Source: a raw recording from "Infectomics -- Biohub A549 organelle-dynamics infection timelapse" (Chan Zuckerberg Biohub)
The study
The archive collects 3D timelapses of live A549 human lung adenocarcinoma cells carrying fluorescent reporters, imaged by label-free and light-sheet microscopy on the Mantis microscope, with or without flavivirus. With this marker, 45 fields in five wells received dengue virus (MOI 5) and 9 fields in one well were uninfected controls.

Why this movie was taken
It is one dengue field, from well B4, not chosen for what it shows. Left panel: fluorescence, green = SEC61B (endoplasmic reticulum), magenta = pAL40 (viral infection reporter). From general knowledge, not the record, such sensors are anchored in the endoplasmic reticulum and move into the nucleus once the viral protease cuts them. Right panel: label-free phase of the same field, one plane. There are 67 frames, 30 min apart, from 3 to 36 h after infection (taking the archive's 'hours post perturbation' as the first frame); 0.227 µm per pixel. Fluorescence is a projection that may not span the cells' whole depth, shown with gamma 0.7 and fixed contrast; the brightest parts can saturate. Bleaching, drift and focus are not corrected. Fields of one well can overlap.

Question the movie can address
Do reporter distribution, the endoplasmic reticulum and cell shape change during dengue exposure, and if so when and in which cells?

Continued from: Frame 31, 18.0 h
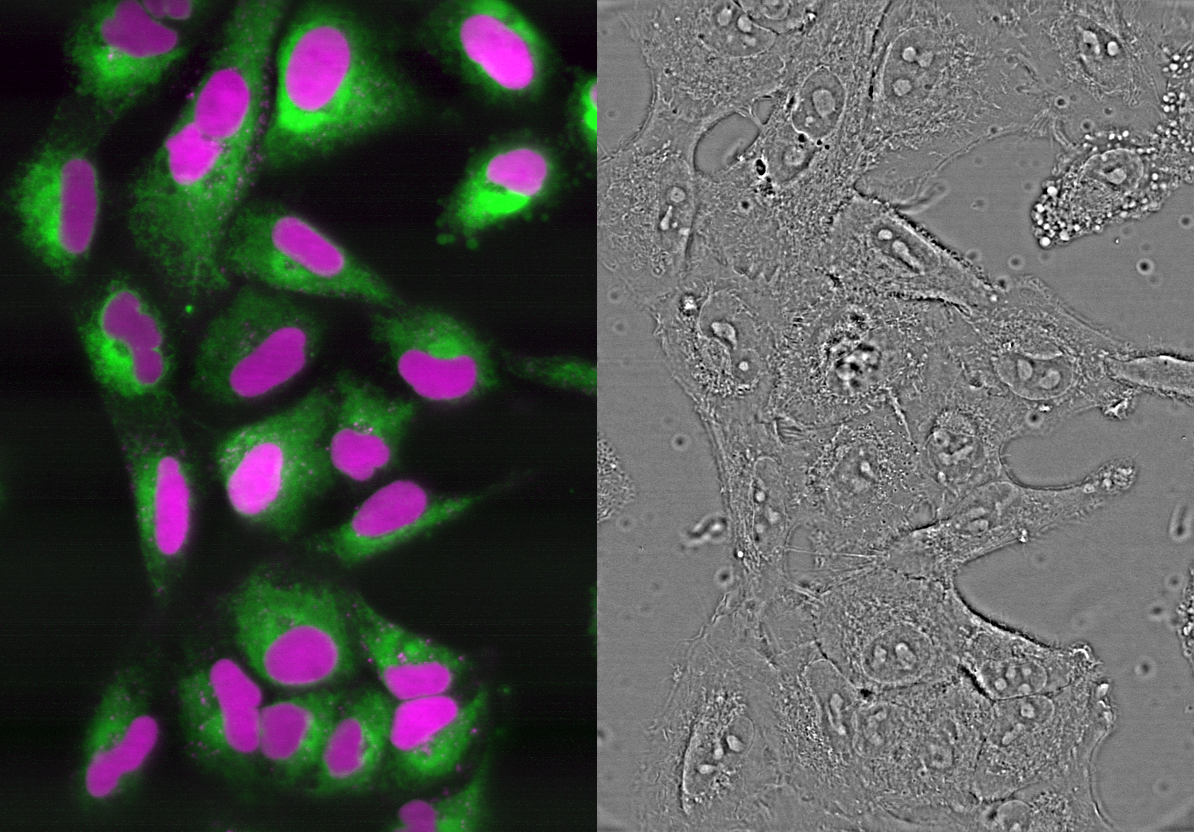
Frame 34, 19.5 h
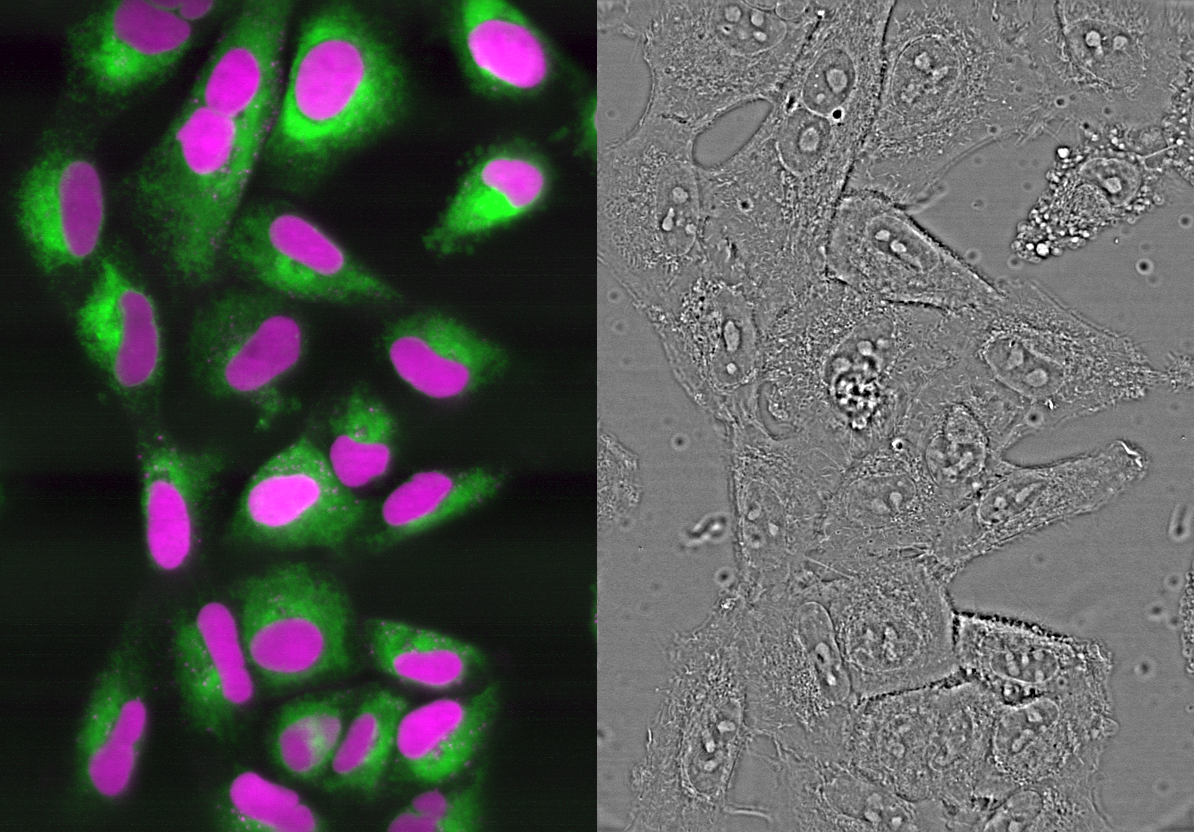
Reporter stays nuclear in every visible cell with no death or division, so this interval mainly tests whether the uneven endoplasmic reticulum is a lasting viral change. Mostly it still looks mobile. The left-middle cell's constricted nucleus relaxed into a smooth oval by 19.5 h without rounding, so it was not entering mitosis; its SEC61B-dense zone remains alongside, probably having pressed on the nucleus. The top-centre cell's dense zone below the nucleus spread into a broader perinuclear collar, whereas the blebbed cell kept its one-sided density and an intact nucleus.

One of the last holdout's daughters develops a SEC61B-rich area over part of its nucleus from 18.5 h, with less reporter there. Membrane overlapping or indenting the nucleus is likelier than leakage, since no general rise in cytoplasmic reporter accompanies it. A similar pale cap on the left spindle-shaped cell's nucleus was gone by 19.5 h, so such features can reverse.

The cells remain motile: the newest daughters' touching nuclei separated, and the central cell's nucleus reoriented as its body changed shape.

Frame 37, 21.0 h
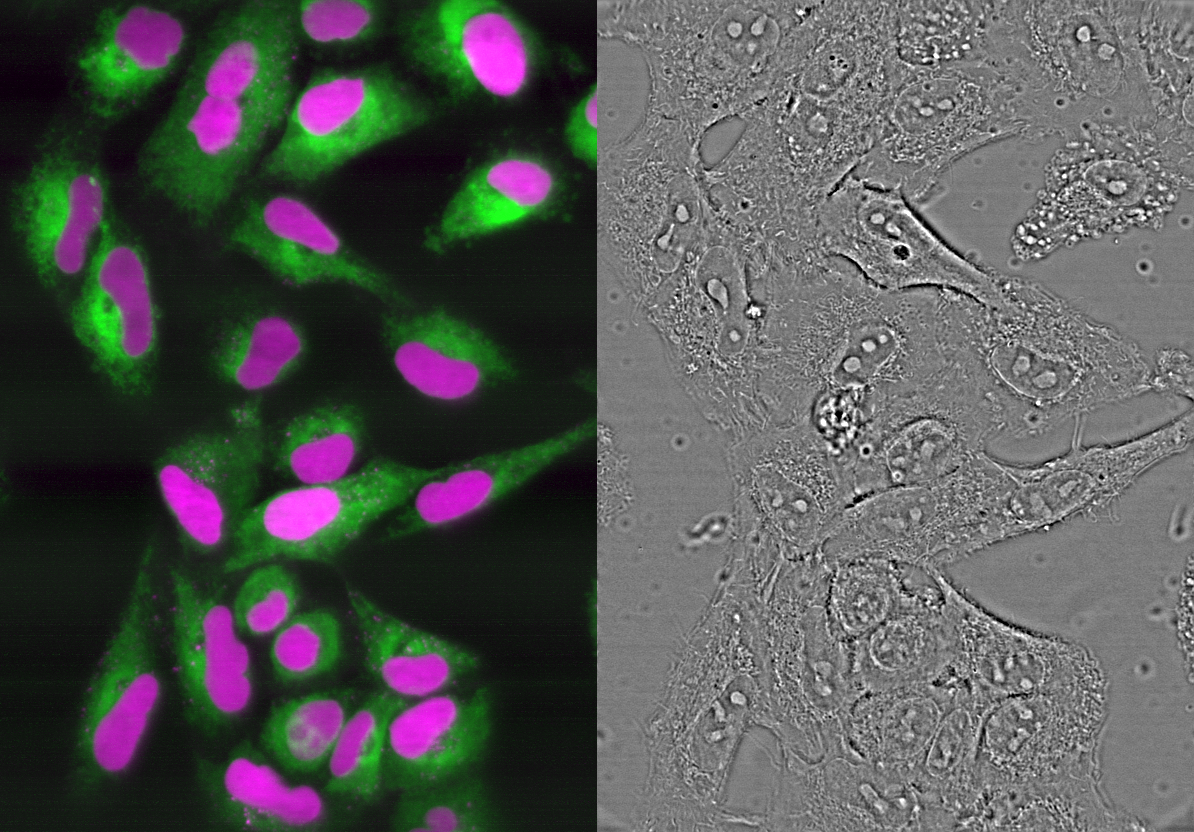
Two more reporter-shifted cells complete mitosis, showing again that the shift and the division cycle coexist. By 20.0 h the top-centre cell and the large cell above the last holdout's daughters had retracted, and pAL40 had spread through their cytoplasm, probably as their nuclear envelopes became permeable. In the lower cell SEC61B surrounded a reporter-poor central region, probably chromosomes and spindle. Both pairs were separating by 20.5 h, with vigorous blebbing in the lower pair. Two intact daughters by 21.0 h make cytokinetic blebbing likelier than death. All four nuclei are reporter-rich by then, so reloading took about half an hour, though the lower daughters remain compact.

The top-centre cell's broadening SEC61B collar therefore preceded division and no longer supports viral remodelling. The blebbed cell and left-middle cell retain dense zones, while the holdout's daughter keeps its SEC61B-rich nuclear patch, now ring-like, so a membrane-filled indentation remains plausible. In the spindle cell below the binucleate one, a small round body appears beside the nucleus at 20.5 h and leaves a gap in SEC61B by 21.0 h. It could be a vacuole or lipid droplet; isolated dark bodies also occur in uninfected cells, so it is not specific to infection. The right spindle cell extends a long process, still motile.

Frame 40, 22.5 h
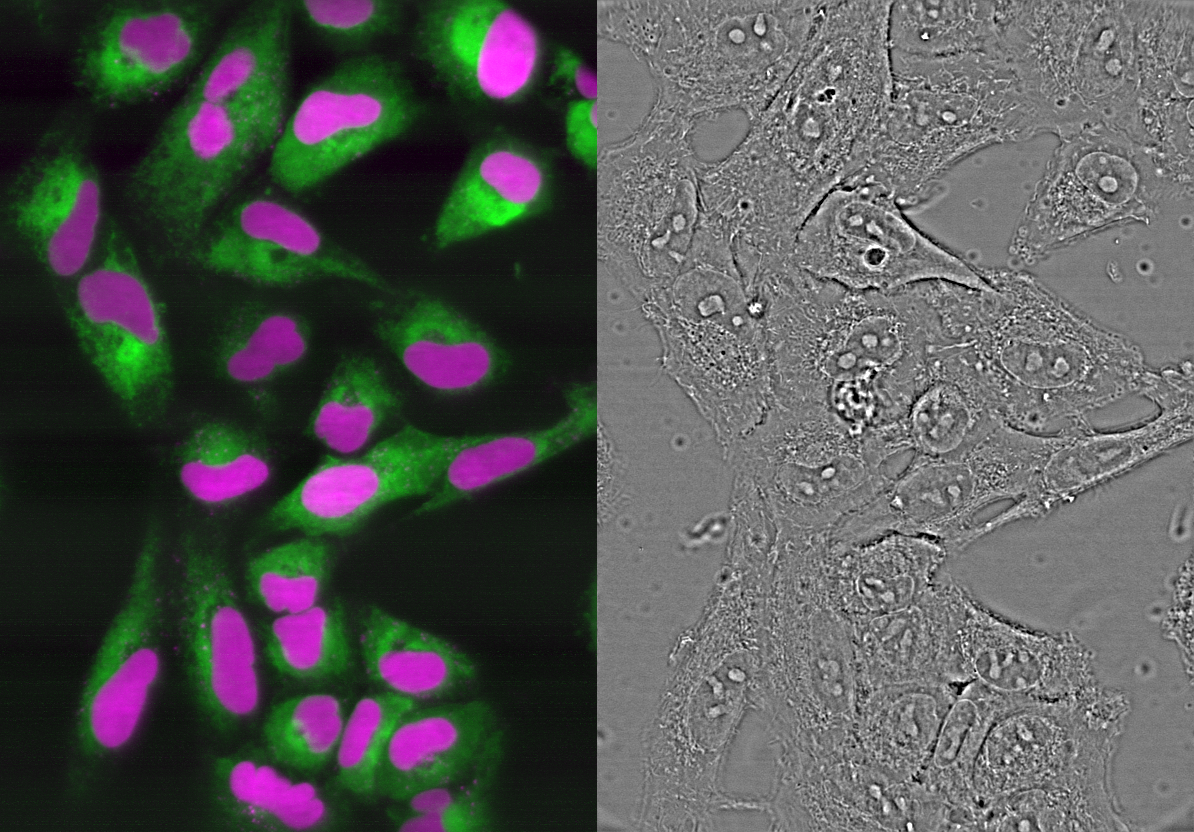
The cells spend this interval reorganising around reporter-filled nuclei, with no death or new division. In several, the nucleus bends around a SEC61B-dense zone: the left cell above the lower cluster turns its nucleus into a kidney shape by 22.0 h, and its neighbour and the newest upper daughter develop similar notches. Crowded endoplasmic reticulum, the centrosome or viral replication membranes could all press there. The daughter's notch appears as it re-spreads, so ordinary post-mitotic organisation is likely at least for that cell.

In the binucleate cell, the upper nucleus dims in pAL40 by about a fifth to a third from its 20.5 h level, lowest at 21.5 to 22.0 h, just as SEC61B over it rises several-fold; by 22.5 h both are returning. The surrounding cytoplasm does not gain reporter, so membrane sliding over a flattened nucleus fits better than leakage. The holdout daughter's ring-like nuclear patch shifts to a notch at the nuclear edge by 22.5 h, supporting membrane indentation there too. A fold across another lower nucleus also appears at 21.5 h and fades by 22.5 h.

The blebbed right-hand cell loses most of its blebs by 22.0 h and flattens, yet keeps its one-sided SEC61B density and nuclear pAL40. Its blebbing was therefore reversible, while the dense zone is among the best candidates for lasting remodelling. The SEC61B-free body in the upper spindle cell has grown.

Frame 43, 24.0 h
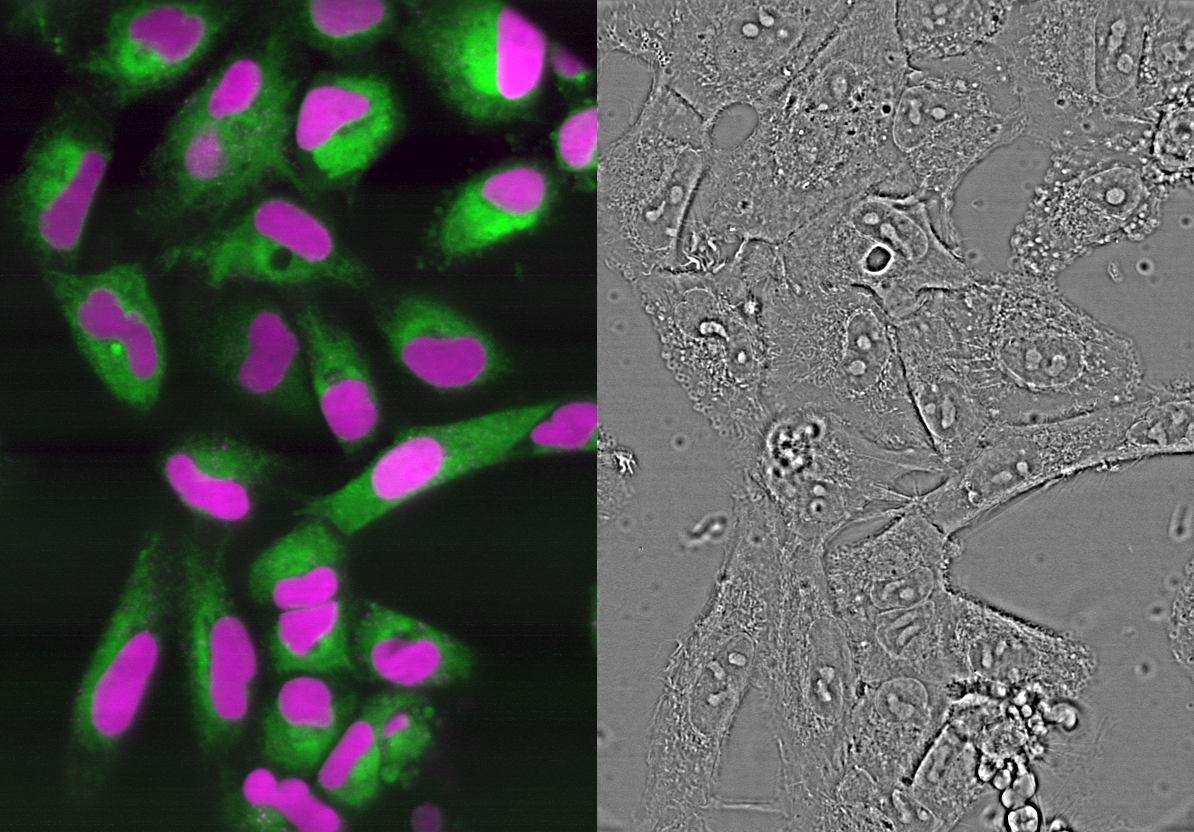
Cell death returns to the lower cluster, and its speed and shape look apoptotic. The rightmost cell of the lower group was spread with an intact, pAL40-rich nucleus at 23.5 h; by 24.0 h it has collapsed into blebs, with only small reporter-rich remnants left. A cell at the bottom edge probably began dying first, since blebs appear there by 23.5 h. Infection could drive both deaths, but equally reporter-rich neighbours survive.

In the upper-left binucleate cell, the lower nucleus now loses pAL40 signal from 23.0 h while its partner, which dimmed about two hours earlier, is bright again. SEC61B over the lower nucleus rises as its reporter falls, and the cytoplasm gains no reporter. Endoplasmic reticulum lying over, or pressed into, a thinned nucleus explains that pairing better than a leaky envelope or failed import, though a focal shift could contribute.

The right-hand cell blebs at 23.0 h, smooths, then blebs again, keeping its SEC61B-dense zone. The newest upper daughter's nucleus bends around SEC61B that is denser by 24.0 h, a possible remodelling candidate. The granular debris has left the nucleus it accompanied and now lies by the cell below, weakening my engulfment reading.

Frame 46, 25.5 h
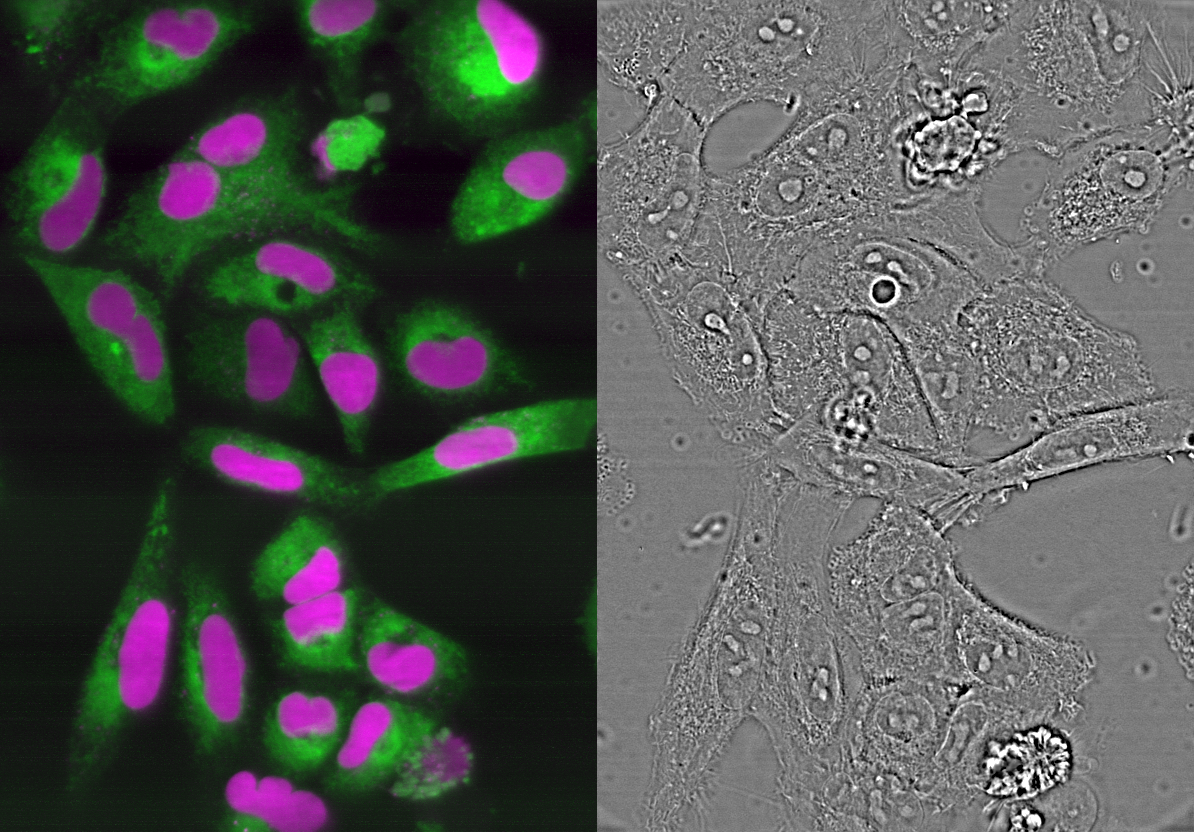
A cell that was a leading candidate for endoplasmic reticulum remodelling has died. The newest upper daughter's nucleus flattened into a crescent around a SEC61B-dense mass by 25.0 h, when small swellings appeared at the cell's lower edge. By 25.5 h the cell had collapsed into blebs around a compact SEC61B-rich body, with only a small pAL40 remnant. The abrupt, fragmenting collapse fits apoptosis. Viral load or ER stress may have contributed, but a membrane-dense zone alone does not prove either; the top-right cell has a similar zone and survives.

The binucleate cell's lower nucleus regained pAL40 signal from 24.5 h and nearly matched its partner by 25.0 h, as the SEC61B over it thinned back to baseline. Each nucleus has now dimmed and recovered in turn, always in step with the membrane covering it. Shape changes of a very flat cell, with endoplasmic reticulum moving over its nuclei, therefore explain this more simply than envelope rupture and repair.

The right-hand cell again sheds its blebs and its SEC61B becomes less concentrated, weakening the case for fixed remodelling there. The granular debris lies beside the nucleus it first accompanied once more, so it may never have left that cell.

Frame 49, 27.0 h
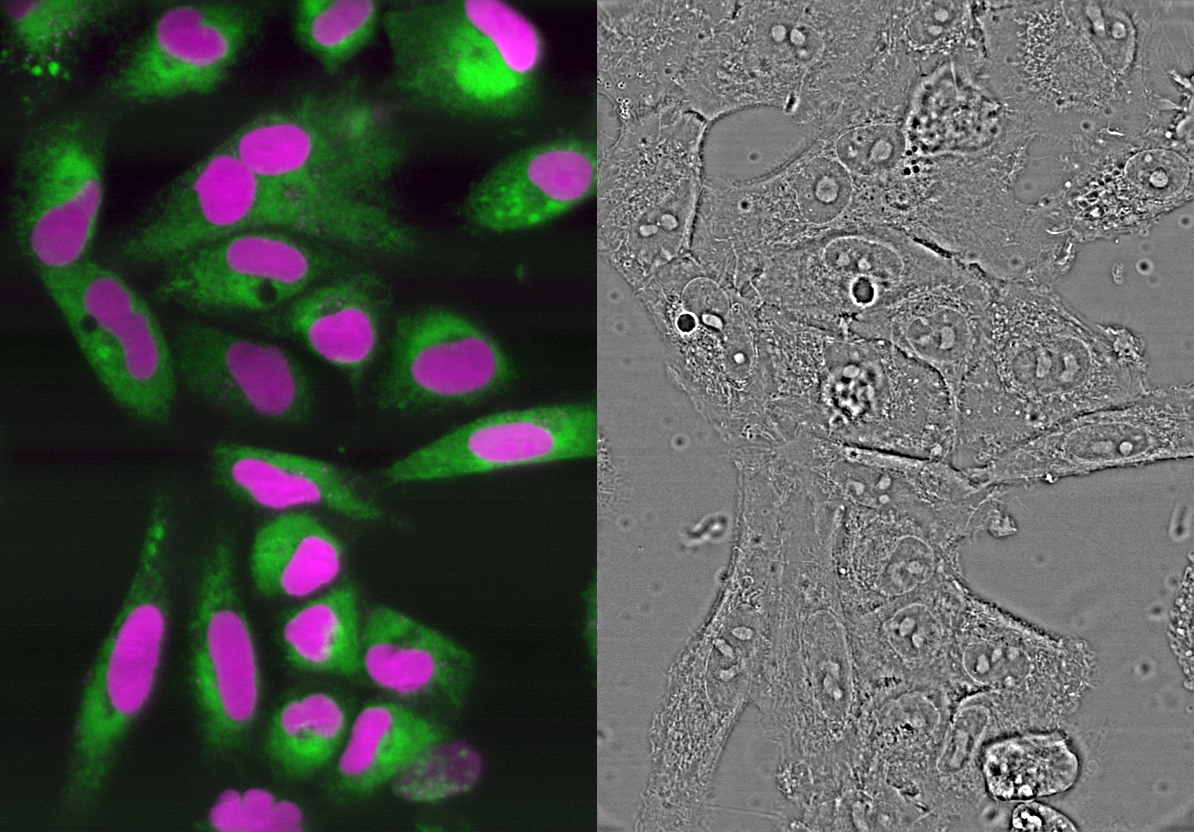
The cells that died are now losing membrane integrity, while the survivors keep pAL40 in their nuclei; no new death or division is visible. The newest upper daughter's remains lost most of their SEC61B signal by 26.0 h, and their blebs had flattened into pale swellings by 27.0 h. The lower-cluster corpse swelled into a smoother outline only at 27.0 h and still holds some reporter. Secondary rupture after apoptosis probably explains both, at different rates.

The right-hand cell's SEC61B breaks from a smooth field into coarse bright patches around small dark gaps by 27.0 h, as matching vesicles appear label-free. Vacuolation or dilated endoplasmic reticulum, from viral or general stress, is plausible, although its nucleus remains intact. A round SEC61B-free vacuole or droplet appears in the left-middle cell, like the one the spindle cell below the binucleate cell has carried for hours.

The binucleate cell's two nuclei now match closely, with little SEC61B over either. The central group's rightmost nucleus relaxes from a kidney shape toward an oval, showing that indentation is reversible there, whereas the top-right cell keeps its SEC61B-dense zone.

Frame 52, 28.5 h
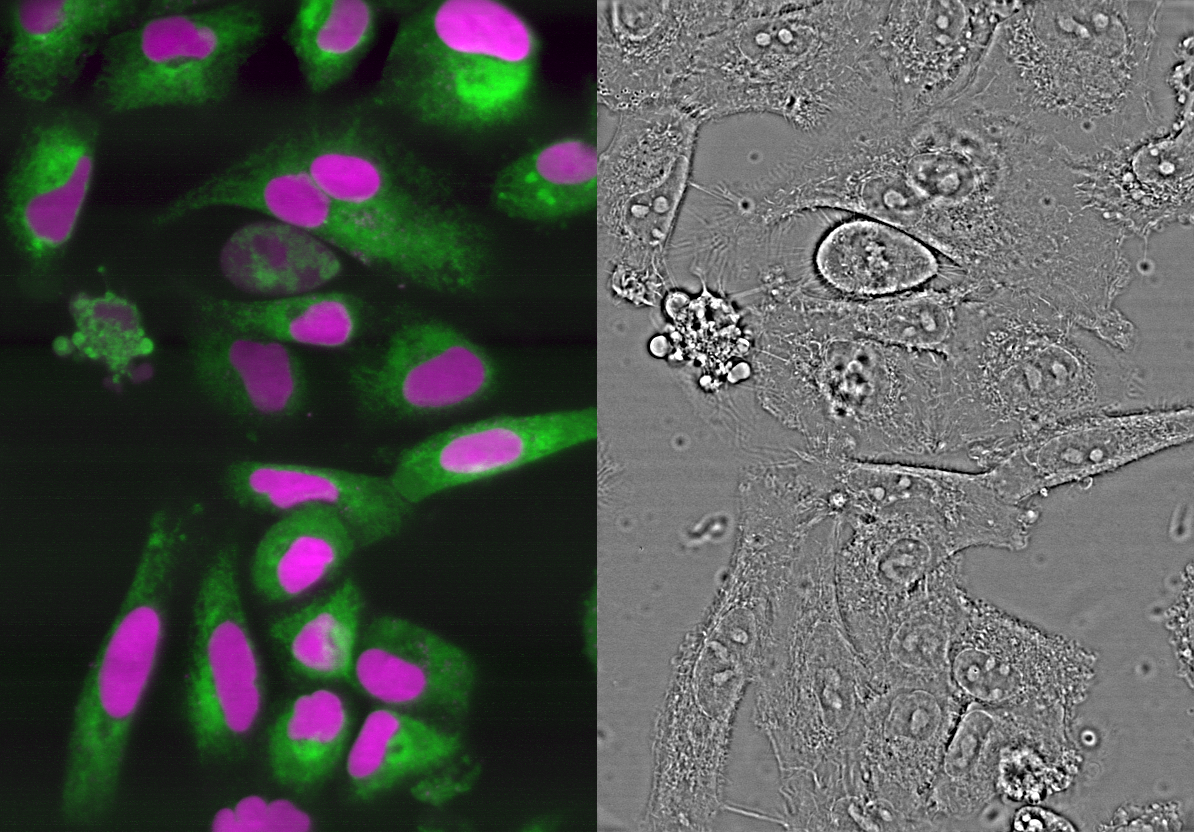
Death reaches the left-middle cell, while the lower-cluster corpse finally loses its membrane barrier. The left-middle cell, which carried a vacuole and a constricted nucleus, was still spread with pAL40 in that nucleus at 27.5 h. By 28.0 h it had collapsed into SEC61B-bearing blebs around small reporter remnants, leaving fine adhesion fibres, which fits apoptosis. The corpse lost most of its pAL40 by 27.5 h but keeps SEC61B debris, as expected if rupture releases soluble reporter faster than membrane-bound protein.

The spindle cell below the binucleate one narrowed by 28.0 h, then became a smooth oval with a bright rim by 28.5 h, with dim pAL40 throughout and SEC61B in irregular patches. Mitotic entry explains this best: reporter spread through the cell in just this way when earlier shifted cells rounded to divide, and the outline is smooth rather than blebbed. A clear spindle zone does not show, so death is not quite excluded.

The right-hand cell keeps its coarse SEC61B patches. The top-right nucleus rounds while its dense zone remains, so that zone does not require a stretched nucleus.

